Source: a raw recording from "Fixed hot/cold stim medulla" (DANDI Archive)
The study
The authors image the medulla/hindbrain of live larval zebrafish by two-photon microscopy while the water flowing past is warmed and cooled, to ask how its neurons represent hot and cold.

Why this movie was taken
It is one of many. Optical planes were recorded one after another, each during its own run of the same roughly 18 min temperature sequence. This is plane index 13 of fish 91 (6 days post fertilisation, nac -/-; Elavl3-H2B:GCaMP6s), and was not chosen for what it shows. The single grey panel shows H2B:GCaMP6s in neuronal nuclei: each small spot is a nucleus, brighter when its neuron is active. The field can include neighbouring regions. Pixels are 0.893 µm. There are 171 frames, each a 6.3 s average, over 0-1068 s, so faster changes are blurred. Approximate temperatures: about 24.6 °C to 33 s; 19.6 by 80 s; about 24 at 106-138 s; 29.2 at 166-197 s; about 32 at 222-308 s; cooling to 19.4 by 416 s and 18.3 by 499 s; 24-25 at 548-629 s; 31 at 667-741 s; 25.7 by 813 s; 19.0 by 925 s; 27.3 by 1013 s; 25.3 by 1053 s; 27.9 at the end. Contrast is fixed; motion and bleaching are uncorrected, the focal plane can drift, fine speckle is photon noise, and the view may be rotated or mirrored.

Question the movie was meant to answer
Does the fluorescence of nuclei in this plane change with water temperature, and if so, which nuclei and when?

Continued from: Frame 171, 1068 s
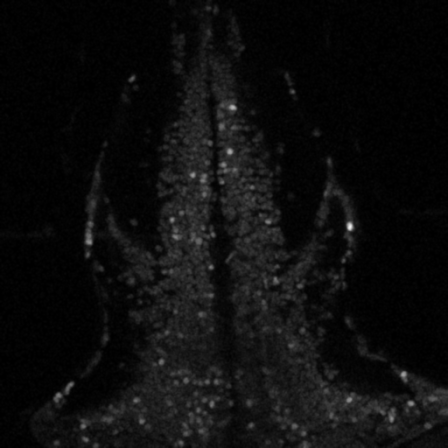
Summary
Hindbrain neurons receive temperature information, probably including relayed trigeminal input, and sustained firing lets calcium brighten nuclear GCaMP6s. From a mostly dim baseline, each of three large coolings drew out the same order of response. Rostral lateral neurons brightened first (about 38-44, 320-333 and 861-880 s), and again during a brief mild cooling (1030-1043 s); at 779-798 s refocusing confuses a further onset. A broad bilateral wave through the medulla and flank chains then built up over about 20-25 s, rising fastest at 69, 396-402 and 898-905 s, each time in water near 21-22 °C. Most of it faded around the end of fast cooling (75-82, 415-440 and 924-942 s), before substantial rewarming. A smaller part persisted on the cold plateaus (471-503 and 942-967 s) and fell within seconds of rewarming (509-528 and 974-993 s). Warming recruited fewer cells (151-163, 214-226 and 660-666 s), most of which dimmed on the hot plateaus, and movement blur at 207 and 999-1011 s accompanied fast heating. Falling temperature with adaptation could explain the main response; so could cold-triggered arousal. The brain also drifted repeatedly between layers, notably near 101-119, 163-214, 346-371, 452-471, 528-641, 779-798 and 986-1068 s, so many apparent changes are refocusing.

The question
Yes for cooling, tentatively for warming. Fluorescence in many nuclei changes with temperature, most convincingly during cooling: rostral lateral nuclei early, even near 29 °C, then scattered medullary and flank-chain nuclei once the water is both cool and falling. The frames at 50-82, 383-440 and 892-930 s show this best, because many nuclei brighten and dim in place. Three other planes of this fish, and one plane of another fish, also brighten broadly in all three cold periods. Midline-flanking and flank-chain groups probably carry some sustained cold signal (471-503 and 942-967 s). Warming responses are weaker and partly coincide with movement, and sustained heat coding is unproven. Focal drift prevents following many cells throughout, direct temperature effects on the sensor are not measured, and behaviour is not recorded, so sensory and motor activity cannot be fully separated.

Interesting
1. The broad wave rose fastest at similar temperatures, about 21-22 °C, in all three coolings, despite starts near 25, 32 and 24 °C, while rostral lateral cells responded near 29 °C in the second. The hindbrain may relay a cooling signal, then gate it by absolute cold. Fairly sure of the order and temperatures, unsure of the gate. Test: vary starting temperature and cooling rate independently, with motion-corrected volumetric imaging.

2. None of the three cold waves smeared the tissue, whereas blurred frames clustered around heating or the period just after rewarming, here and in three other planes of the same fish. Vigorous swimming therefore probably does not cause the cold waves, but may contribute to the warming responses. Fairly sure of the difference in blur, unsure about weak or attempted swims. Test: record the tail or motor nerves with faster imaging, including under paralysis.

3. Flank-chain nuclei brightened with the medulla in all three broad waves and in the third were the slowest to fade. In other planes of this fish the chains thicken into a rim of packed nuclei continuous with the medulla, which suggests central neurons bordering lateral neuropil, although ganglion cells are not excluded. Fairly sure they join; their identity is a guess. Test: register to a brain atlas, label the cranial ganglia, then ablate the chains and repeat the cooling.

